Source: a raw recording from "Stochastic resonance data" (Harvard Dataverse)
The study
The authors patch-clamp isolated rabbit sinoatrial node (heart pacemaker) cells in perforated-patch current clamp, inject sine-wave or noise currents of different amplitudes and image calcium, to examine the role of stochastic resonance. This is one of forty calcium recordings; some may be repeat trials on one cell.

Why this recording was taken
It is the 12.5 pA white-noise trial on one cell, with no drug listed. Frames 1-250 (0-10 s) have no stimulus and serve as baseline; in frames 251-500 (10-20 s) noise is injected through the patch pipette. Timing comes from the protocol and fits the voltage trace, which is not shown. Left: calcium indicator fluorescence (dye not recorded), grey, fixed contrast. Right: same field as smoothed dF/F, black 0 to white 1.89, relative to each pixel's slowly varying 25th percentile; movement or focus shifts also show here. There are 500 frames of 40 ms, each averaging 4 camera frames (100 per second, inferred), binned 2x2, so faster events are blurred. Pixel size unknown. Other cells or debris may be in view; straight horizontal steps or a fine grid are probably camera artefacts. Depositors may have filtered in time. Brightness is not comparable between movies.

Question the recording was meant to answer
What calcium activity, if any, does the cell show without stimulus, and does it differ during noise current?

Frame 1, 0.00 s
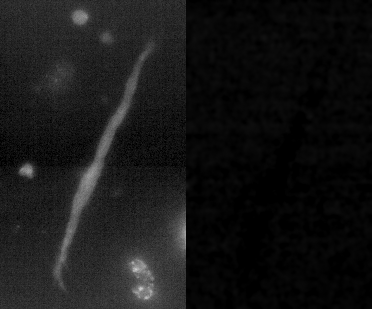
The long, thin spindle is an isolated sinoatrial node cell, a heart pacemaker cell, and at this instant its cytosolic calcium is at its resting level. The indicator is fairly even from tip to tip, and dF/F is flat and black along the whole cell, with no local release or cell-wide transient. The somewhat brighter, wider middle probably reflects thickness, and perhaps the nuclear region, rather than extra calcium.

In working pacemaker cells, funny current, calcium channels and sodium-calcium exchange drive slow diastolic depolarization. Ryanodine receptors on the sarcoplasmic reticulum help by releasing small local calcium signals; the exchanger extrudes that calcium, carrying inward current that pushes the membrane toward threshold. The action potential then opens L-type channels and triggers a near-synchronous transient, after which SERCA refills the store. Some isolated cells do not fire spontaneously, though they may still show local releases.

The experiment asks whether noise current can lift a membrane that rarely or never reaches threshold across it, as stochastic resonance would predict. No stimulus is on until 10 s. One frame cannot separate a pause between beats from true dormancy. The punctate neighbour, probably a damaged cell with compartmentalized dye, and the rounded bodies are also silent.

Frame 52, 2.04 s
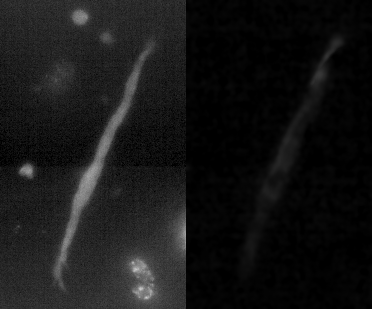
The pacemaker cell is not completely quiet without stimulus: it makes weak local calcium releases, with no cell-wide transient yet. dF/F is still flat at 0.32 s. By 0.52 s a compact patch lights the upper part of the wide middle, with a fainter one just above it. The active places then shift, returning to the upper part of the wide middle at 1.04 s, while a low, uneven signal spreads over much of the cell until about 1.6 s. It has nearly all faded by 1.76 s. A separate rise starts around 2.0 s and by 2.04 s runs along most of the cell, strongest in the upper taper.

Shifting patches suggest local releases from ryanodine receptor clusters, with diffusion and neighbouring releases probably spreading the calcium. An action potential would normally raise calcium more evenly and strongly; the new rise at 2.04 s could be another release episode or the foot of a transient. Slight movement could contribute to the bright, thin upper tip. Whether these releases drive enough exchanger current to bring the membrane to threshold cannot be judged without voltage.

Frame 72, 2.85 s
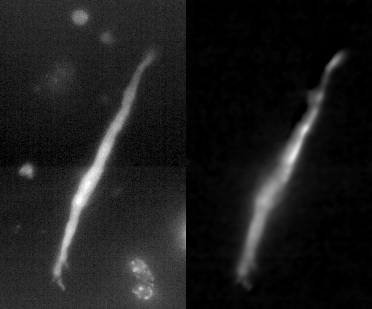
The pacemaker cell fires a spontaneous, cell-wide calcium transient without stimulus, so it is not dormant. Calcium climbs steeply between 2.04 and 2.16 s, and every part of the cell passes half its rise within about 20 ms. This near synchrony favours an action potential opening L-type channels and triggering ryanodine receptors along the whole cell, rather than a slow propagating wave, although voltage is not shown. The weak rise at 2.04 s now looks like the foot of this beat. The earlier local releases had faded about 0.3 s before, so they did not run straight into it; they may still have helped to depolarize the membrane.

The calcium then drives contraction: the upper tip is drawn toward the cell body and the upper half shifts sideways. That movement makes the bright streak beside a dark edge in dF/F, so the streak is not evidence of a release hot spot. Fluorescence stays high until about 2.6 s and then declines, earliest in the upper arm, probably through SERCA reuptake and sodium-calcium exchange. At 2.85 s recovery is incomplete and the upper half is still displaced, although the tip has begun to extend again.

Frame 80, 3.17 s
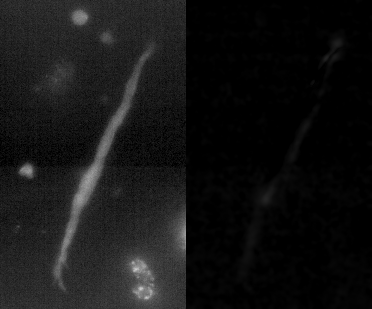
The pacemaker cell is clearing the calcium from its beat and relaxing, and it does so unevenly along its length. The upper arm leads, reaching half its peak about 0.1 s before the middle and lower arm, even when the signal of the whole arm is counted together, so in-plane movement alone is an unlikely cause. No new local release appears. Most of the loss comes between 2.85 and 3.05 s, after which the fall tapers toward rest. This is steeper than the early fall, as would be expected if calcium entry and release had largely stopped, probably after repolarization, leaving SERCA and sodium-calcium exchange unopposed. The whole transient therefore lasts about 1 s, or 0.8 s at half height.

As calcium drops, the myofilaments release and the upper tip extends outward again, so the thin streaks left there in dF/F probably reflect movement. The last clear residue sits in the widest part, where the nucleus may lie. In ventricular cells nuclear calcium decays late, probably because it must largely diffuse out through pores (PMC6373492); cell thickness or incomplete relengthening could also contribute. The cell is close to rest, and whether diastolic releases resume cannot yet be seen.

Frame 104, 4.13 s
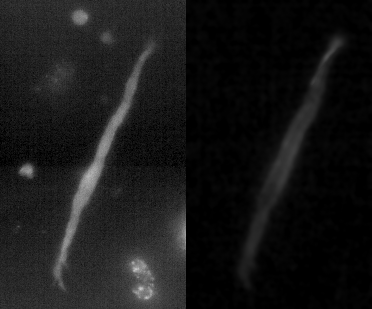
The pacemaker cell completes a quiet diastole and begins a second spontaneous beat, so its unstimulated activity is repetitive but slow. From 3.33 to 3.81 s its calcium stays near rest, apart from a barely detectable patch in the upper half at 3.49 s. A faint patch appears in much the same region at 3.97 s; the rise then spreads over the upper half by about 4.05 s, the lower arm joins one frame later, and by 4.13 s calcium is up along the whole cell, including the wide middle. The onset is about 2 s after the last, whereas regularly beating isolated rabbit node cells average about 0.4 s (PMC5612473).

The late patch could be a diastolic ryanodine receptor release helping exchanger current reach threshold, but it is close to noise. The upper half leads only by about 40 ms during the weak foot, and the steep rise then begins everywhere together, which again favours an action potential over a wave. The cell has not visibly shortened, as expected if calcium leads contraction. The upper-tip streak persists through diastole, so it probably reflects a small change in resting position rather than ongoing release.

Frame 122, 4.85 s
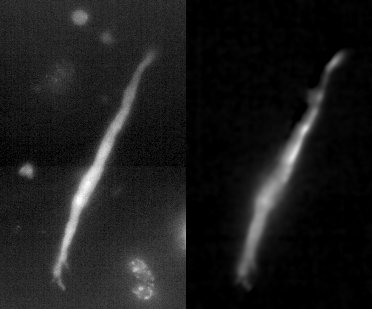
The pacemaker cell completes the upstroke of its second spontaneous beat, then contracts. Calcium passes half its rise all along the cell by 4.17 s, before the upper tip has moved. The tip is then drawn toward the cell body, mostly between 4.21 and 4.49 s. This lag of roughly 0.1 s fits excitation-contraction coupling: calcium must bind troponin and cross-bridges must cycle before the cell shortens. The forked lower end barely moves, probably because it adheres to the dish, so shortening appears mainly at the freer upper end.

Calcium stays high through about 4.61 s, starts to ease by 4.73 s, and is clearly falling at 4.85 s while the upper half is still displaced. The sustained phase probably reflects continued L-type entry and release balancing removal, with SERCA and sodium-calcium exchange now gaining. The course closely resembles the first beat, supporting a repeatable, action-potential-like event. The intense upper-half streak beside a dark edge again develops with the sideways shift, so it is not evidence of local release.

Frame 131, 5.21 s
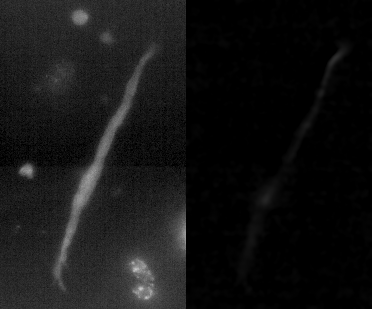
The pacemaker cell clears the calcium from its second beat and relaxes. The upper arm again leads the fall by about 0.1 s and the middle and lower arm follow, with no new local release. The steepest loss over the cell as a whole comes between about 4.85 and 5.01 s, and the fall then flattens toward rest by 5.21 s. That shape fits removal by SERCA and sodium-calcium exchange once entry and release have largely stopped, probably after repolarization, with pumping slowing as less calcium remains.

As calcium falls, the upper tip extends again and the dark movement edge beside the upper half disappears, so the myofilaments are releasing. The last clear patch away from the tip is again in the wide middle. Its return in the same place makes slow nuclear clearance more plausible than a chance release, although thickness could still contribute.

This transient is slightly briefer than the first, 0.73 against 0.79 s at half height, and otherwise follows much the same course, so the unstimulated cell appears to handle calcium reproducibly from beat to beat. The exchanger's inward current during this decline probably also aids early diastolic depolarization, but voltage is not shown.

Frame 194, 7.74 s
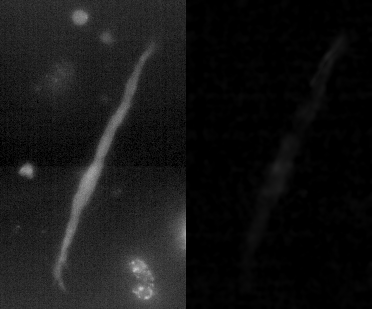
The pacemaker cell skips the beat its earlier 2 s spacing predicted and instead shows local calcium releases. A full transient lasts about 1 s, too long to hide between these samples, so at least 3.6 s have passed since the last onset; the unstimulated rhythm is irregular as well as slow.

Calcium is near rest at 5.61 s. By 6.49 s a discrete patch appears beside the wide middle, just toward the upper end from the late residue of the last beat. It has mostly faded by 6.89 s without recruiting the cell. At 7.29 s the same region is active again with a second patch farther up, and by 7.74 s a weak, uneven rise covers much of the cell. The cell does not visibly shorten, so movement is an unlikely cause.

Ryanodine receptor clusters probably produce these releases, perhaps more readily as the store refills. The resulting exchanger current apparently did not reach threshold at 6.49 s. The broader rise resembles the foot of the first beat, but could still fade.

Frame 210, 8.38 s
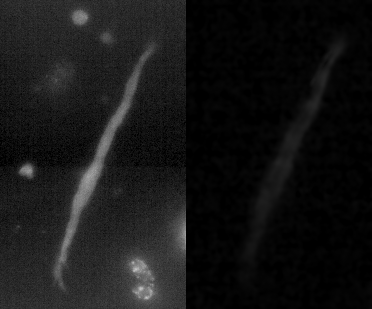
The pacemaker cell's broad release at 7.74 s fails to become a beat, but another rise now involves nearly the whole cell. Calcium stays weakly raised through 7.94 s and is fading by 8.06 s. Its strongest part seems to shift from the wide middle toward the lower end, which could be neighbouring ryanodine receptor clusters recruiting one another, though the change is close to noise. A discrete release then appears at 8.18 s at the upper edge of the wide middle, near the 6.49 s site, and weakens by 8.26 s. That recurrence suggests a favoured release site.

By 8.38 s the patchiness has given way to a smooth, low rise along the cell, without visible shortening. Such evenness fits the start of an action-potential-triggered transient better than local release, although it is still weak. The 7.74 s rise therefore was not the foot of a beat; resemblance to a foot does not guarantee threshold.

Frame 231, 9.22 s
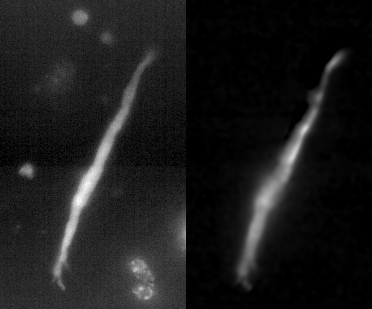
The pacemaker cell does reach threshold this time and fires its third spontaneous beat, so the smooth rise at 8.38 s was the foot of a full transient. Calcium jumps along the whole length by 8.50 s with no visible front, again favouring an action potential that opens L-type channels and recruits ryanodine receptors throughout. The upper tip is drawn in mostly between 8.50 and 8.82 s, lagging calcium as before. Calcium stays high until about 9.06 s, then drops clearly by 9.22 s while the cell is still shortened; the streak and dark edge in the upper half again reflect that movement.

This beat starts about 4.3 s after the second, roughly twice the previous interval, yet its course is similar. The irregularity therefore probably lies in how reliably diastolic depolarization reaches threshold, rather than in calcium handling once a beat begins. No noise is on yet, so this slow, variable firing is the baseline for comparison.

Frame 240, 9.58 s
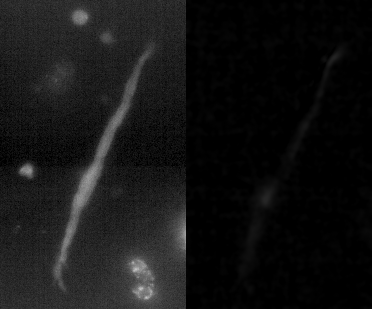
The pacemaker cell clears the calcium from its third beat and relaxes. As before, the upper arm leads by about 0.1 s and the middle and lower arm follow, with no new local release; most of the loss comes between 9.22 and 9.46 s, then the signal tapers close to rest by 9.58 s while the upper tip extends again. The fall from half to a tenth of the peak takes about 0.2 s, as in the first two beats, so SERCA and sodium-calcium exchange probably remove calcium about as well after the long pause as after the short one. What differs is the plateau: this transient lasts 0.82 s at half height, against 0.73 s for the beat that followed only 2 s of recovery, perhaps because the longer rest let channels recover and the store refill.

The last residue away from the tip sits in the wide middle for the third time. That consistency favours a fixed cause, such as slow nuclear clearance or cell thickness, over a chance release.

The baseline now holds three beats, separated by about 2 and 4.3 s. When noise starts at 10 s, the cell will be only about 1.6 s past its last onset. A beat soon afterwards could therefore be spontaneous; the noise effect must be judged from the rate over the whole stimulated period.

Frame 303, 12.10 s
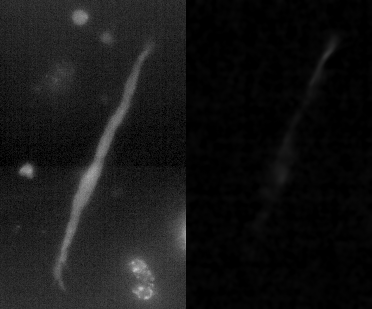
Noise current has been on for about 2 s, yet the pacemaker cell has not fired; it shows only weak local calcium releases like those in its unstimulated pause. A roughly 1 s transient could not have been missed, so at least 3.6 s have passed since the last onset. Calcium is near rest at 10.02 and 10.42 s. A small patch lights the upper edge of the wide middle at about 10.66 s, and faint patches follow in the upper half at 10.82 s. By 11.26 s a low, uneven rise covers much of the cell, and it soon peaks at that same edge. It has mostly faded by 11.70 s, then a similar rise returns by 12.10 s.

The cell stays extended, so contraction is not the cause, though the steady upper-tip streak still probably reflects resting position. Recurrence near the 6.49 and 8.18 s sites supports a favoured cluster of ryanodine receptors. Noise could add small depolarizations that open some calcium channels, but the baseline resemblance makes spontaneous release sufficient. The 12.10 s rise could fade or precede a beat.

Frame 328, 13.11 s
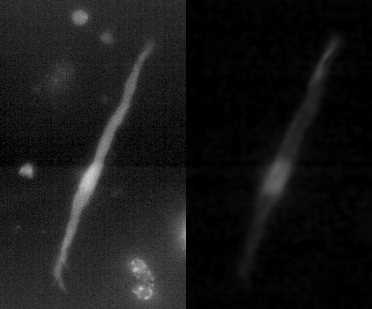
The pacemaker cell makes its strongest local calcium release so far, in the wide middle, while calcium also rises more weakly along its whole length. The 12.10 s rise did not lead to a beat: it faded by 12.42 s, and the cell was near rest at 12.59 s. A small patch then appeared at the upper edge of the wide middle at 12.79 s, near the favoured site, and a faint, uneven rise spread around it by 12.95 s.

By 13.11 s the middle holds a compact, fairly sharp-edged block of high calcium, as if neighbouring ryanodine receptor clusters had recruited one another into a short wave. The lower, smooth rise toward both tips is too distant and even for diffusion from that block, so it probably marks an action potential beginning, perhaps helped to threshold by exchanger current. The cell has not yet shortened. If this becomes a beat, it comes about 4.7 s after the last onset, no sooner than baseline intervals; noise could have contributed, but this sequence cannot show it.

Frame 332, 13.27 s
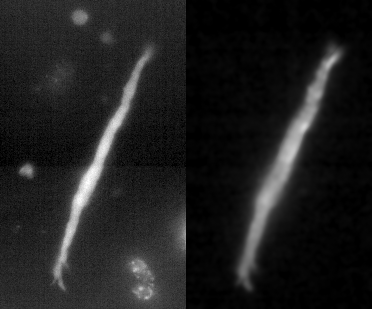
The pacemaker cell fires its fourth beat, the first seen during noise, so the smooth rise at 13.11 s was the start of a full transient. In one 40 ms step calcium jumps along both arms to nearly match the wide middle, and the block's edges vanish. Calcium waves in other heart cells travel only about 0.1 mm/s, too slow for this, so an action potential probably opened L-type channels throughout.

Calcium keeps rising more slowly to 13.27 s. The stretch that released early now looks slightly dimmer than the regions on either side, but it was equally dim at this stage of the three baseline beats, which had no such block beforehand. The early release has therefore not visibly emptied its store or left its ryanodine receptors refractory; a fixed property, such as its brighter resting signal, more likely lowers its relative rise. The upper tip begins to draw in by 13.23–13.27 s, so the sharpest bright spots in the upper half partly reflect contraction.

The local release immediately preceded this beat, consistent with exchanger current aiding threshold, but a contribution from noise cannot be separated without voltage.

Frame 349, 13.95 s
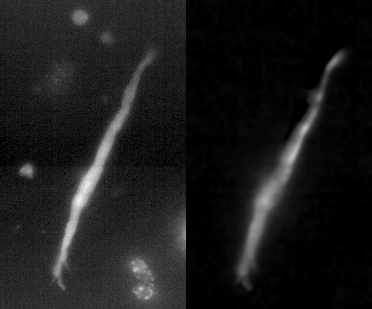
The pacemaker cell holds its calcium high while it contracts, then begins clearing the fourth beat. Calcium stays near its peak until about 13.71 s, eases by 13.83 s and is clearly lower along the cell by 13.95 s, with the upper arm again about 0.1 s ahead of the middle and lower arm. Ongoing L-type entry and release probably balanced removal during the plateau; SERCA and sodium-calcium exchange then gained as repolarization likely shut entry down. Shortening develops mainly by 13.51 s and outlasts the start of the fall, so the upper-half streak and dark edge again mix movement with calcium.

The clear fall comes about 0.8 s after onset, as in the baseline beats, so noise and the preceding local release have not obviously altered the transient's duration. The early-releasing stretch stays dimmer than the streak above it throughout the plateau, to the same degree as in the baseline beats, which points to a fixed cause rather than to refractory ryanodine receptors.

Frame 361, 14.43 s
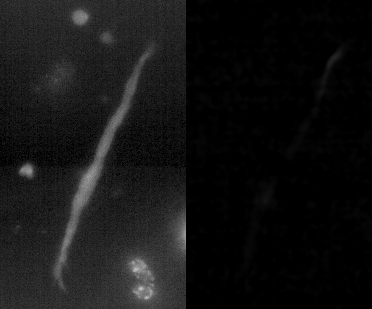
The pacemaker cell clears the calcium from its fourth beat and relaxes, now under noise. The upper arm finishes first and the middle and lower arm follow, most of the loss coming from 13.95 to about 14.19 s before the signal tapers close to rest by 14.43 s, with no new local release. The dark movement edge beside the upper half is gone by 14.03 s and the upper tip extends again as the myofilaments release.

The transient lasts 0.82 s at half height, the same as the last baseline beat, and falls from half to a tenth of its peak in about 0.2 s, as in every earlier beat. Removal by SERCA and sodium-calcium exchange therefore appears unaltered by the noise or by the strong release before this beat. A faint residue again lingers in the widest part, for the fourth time, which further favours a fixed cause such as slow nuclear clearance or thickness.

One beat in about 4.4 s of noise is no clear departure from three in the 10 s baseline; the next interval will be more informative.

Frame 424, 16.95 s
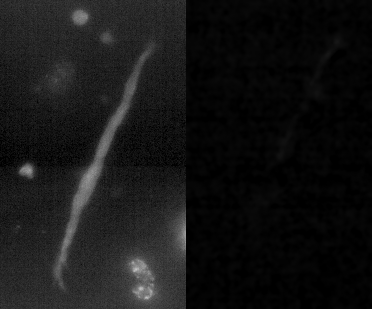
The pacemaker cell again fails to fire under noise and instead builds up local calcium releases that fade without a beat. Calcium is at rest at 14.83 s and faintly raised in the wide middle at about 15.2 s. By 15.71 s a discrete patch marks the favoured site at that region's upper edge. Several patches dot the cell by 16.11 s and, after a brief lull, a low, uneven rise runs through the middle and upper half at 16.51 s, which is weakening by 16.95 s without contraction.

In all three long pauses, the first releases in the wide middle appear about 2.0–2.3 s after the last beat's onset. In regularly beating rabbit cells this delay averages about 0.3 s (PMC5612473), so release here restarts unusually late. The similar delay with or without noise suggests that store refilling and ryanodine receptor recovery set when release resumes; noise-driven calcium entry is not needed to explain it.

At least 3.8 s have passed since the last onset. One beat in nearly 7 s of noise gives no sign of faster firing than baseline, though voltage could be fluctuating below threshold.

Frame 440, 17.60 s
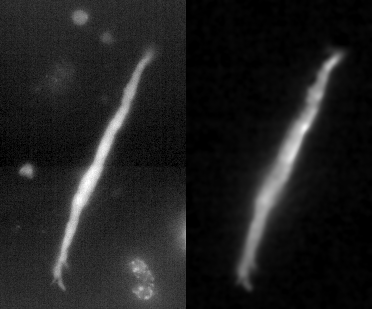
The pacemaker cell fires its fifth beat, the second under noise, again just after a strong local release. Weak calcium patches at 17.07 and 17.15 s gather at the upper edge of the wide middle, where a compact block brightens from 17.19 s, standing by 17.27 s above a very faint rise along both arms. By 17.39 s calcium is clearly up along the whole length, while the local peak has shifted slightly toward the lower end, as if ryanodine receptor clusters were recruiting neighbours in a short wave. The near-uniform jump by 17.47 s outpaces any such wave, favouring an action potential; the upper tip is drawn in by 17.60 s.

As at 13.11 s, the release led the cell-wide jump, this time by about 0.2 s, and probably supplied exchanger current that helped the membrane reach threshold. The favoured site thus behaves like a local trigger, although causation needs voltage.

The interval, about 4.3 s, matches the longer of the two baseline intervals. Two beats in 7.6 s of noise still show no clear speeding.

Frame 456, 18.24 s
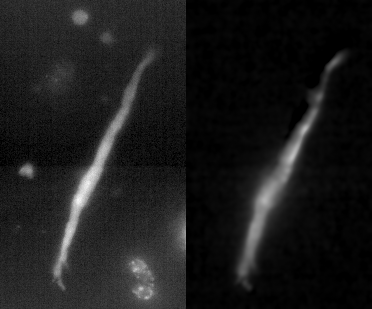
The pacemaker cell sustains its fifth beat and then starts to clear it, following much the same course as the earlier ones. Calcium stays near its peak from 17.72 to about 18.04 s while the cell is shortened, eases by 18.12 s and falls clearly by 18.24 s. The upper half is still displaced then: the dark edge beside it has become more extensive as the calcium signal that partly masked the sideways shift fades. L-type entry and release probably matched removal during the plateau, before repolarization let SERCA and sodium-calcium exchange gain.

The fall is furthest along in the upper arm, about 0.1 s ahead of the middle and lower arm, as in all four earlier beats. The lead remains when the signal of the whole arm is counted together, so in-plane movement alone is an unlikely cause. The lower arm is just as narrow yet falls with the middle, so more membrane per volume does not explain the lead; regional differences in SERCA or exchanger activity could, as could movement out of focus.

The clear fall again comes about 0.8 s after onset, so neither noise nor the preceding local release has visibly altered the transient's duration.

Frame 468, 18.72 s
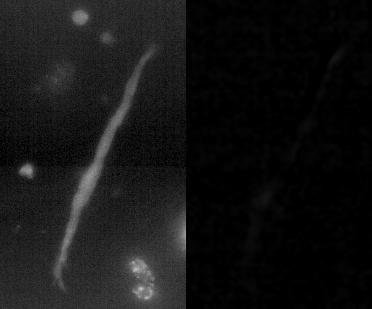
The pacemaker cell clears the calcium from its fifth beat and relaxes, ending the second transient under noise much as it ended the baseline ones. Calcium falls along both arms with no new local release, most steeply from 18.24 to about 18.48 s, then tapers close to rest by 18.72 s. This fits SERCA and sodium-calcium exchange working against little remaining entry. The dark movement edge is nearly gone by 18.32 s and the upper tip extends as the myofilaments release.

The upper arm keeps its lead to the end: it is down to a tenth of its peak by about 18.37 s, the lower arm not until about 18.53 s. The thin streak left along the upper arm reflects movement and makes the arms look more alike than they are. The wide middle is the last to clear for the fifth time, though only slightly behind the lower arm, so slow nuclear clearance or local thickness remains possible.

Noise has now accompanied two beats in 8.7 s, against three in the 10 s baseline. At the shortest interval seen, about 2 s, only one more beat could fit before recording ends.

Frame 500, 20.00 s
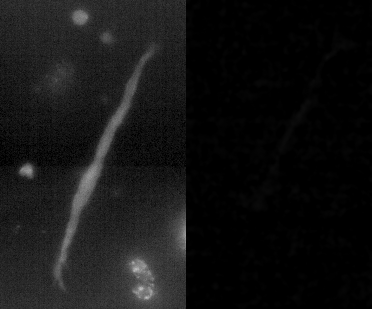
The pacemaker cell ends the recording in another slow diastole, with local calcium releases but no sixth beat. Calcium returns to rest by about 18.92–19.16 s. The favoured site at the upper edge of the wide middle then lights weakly at 19.36 s, fades by 19.56 s and lights again at 19.80 s with a short extension into the upper arm. By 20.00 s only a very faint rise remains along the upper half and middle, without shortening. Ryanodine receptor clusters there have probably recovered as the store refilled: the 19.36 s release comes about 1.9 s after the last onset, close to the delay in the earlier pauses.

Without stimulus, the cell already showed local releases and three slow, irregular beats. Noise accompanied two beats whose transients and intervals match the third baseline beat, so this trial shows no faster firing. The weak releases between beats also took up less of the pauses in noise than in the baseline, though this waning could be slow rundown. With so few beats, and without voltage, a small or subthreshold effect cannot be excluded.

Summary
An isolated rabbit sinoatrial node cell fired slowly and irregularly, alternating between patchy local calcium releases and cell-wide transients. Ryanodine receptor clusters probably make the local releases. The resulting sodium-calcium exchanger current can help bring the membrane to threshold, but releases around 0.5–1.6, 6.49, 7.74, 11.3, 12.10 and 16.51 s faded without a beat.

Five cell-wide transients began near 2.1, 4.2, 8.4, 13.1 and 17.4 s. Calcium passed half its rise within about 20–30 ms from tip to tip, favouring action potentials that opened L-type channels over slow waves. Shortening lagged calcium and showed mainly at the upper end, as in 4.85 s. Calcium stayed high for about half a second, then fell, the upper arm leading by about 0.1 s in every beat, and neared rest about 1.1–1.3 s after onset (9.58 and 14.43 s). SERCA and the exchanger probably cleared it. After similar pauses the transients lasted the same with and without noise (0.82–0.83 s at half height); the beat after only 2 s of recovery was briefer (0.73 s). The variability lies mainly in when the cell reaches threshold.

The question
The movie answers this partly. Without stimulus, the cell showed local releases (0.52, 6.49, 7.74, 8.18 s) and three beats (2.1, 4.2, 8.4 s), so it was not dormant. During noise it showed similar releases (10.66, 11.3, 12.10, 16.51, 19.36 s) and two beats (13.1 and 17.4 s). There was no sign of faster or more regular firing. The baseline intervals were about 2.1 and 4.3 s; the interval spanning noise onset was about 4.7 s and the one within noise about 4.3 s. Slowing had therefore begun before noise. Weak releases between beats waned during the noise period, which could be rundown. Five beats, with no voltage shown, cannot exclude a small or subthreshold effect. Recording 586, at the same noise amplitude and apparently of the same cell, differs: no cell-wide transient in its 10 s baseline, then the first about 2.4 s into noise. Any effect may depend on whether the cell is already firing; one trial of each kind cannot show it.

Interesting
Local release recurred at the upper edge of the wide middle (0.52, 1.04, 6.49, 8.18, 10.66, 12.79, 15.71, 19.36 s). Ryanodine receptors there may be denser or more excitable. I am fairly confident of the recurrence, less of the cause. Fast confocal imaging followed by receptor labelling of the same cell could test it.

Strong, compact releases led both beats during noise by about 0.15–0.2 s (12.99–13.11, 17.19–17.35 s), while none of the three baseline beats had one; weaker ones failed. A strong release may carry exchanger current to threshold; early depolarization could instead have promoted the release. The difference is clear in this trial, but with two beats against three I have low confidence that noise caused it. Simultaneous voltage, repeat trials with and without noise, and exchanger block could separate these.

Clearance was uneven in all five beats: upper arm first, then the lower arm, and the wide middle last by a small margin (5.21, 9.58, 14.43 s). The middle could be slow nuclear clearance or local thickness. The equally narrow lower arm was slow too, so surface-to-volume ratio does not explain the upper arm's lead; regional SERCA or exchanger activity, or movement out of focus, could. The pattern is likely real, its cause uncertain. A nuclear stain, confocal sections and a contraction blocker could test it.

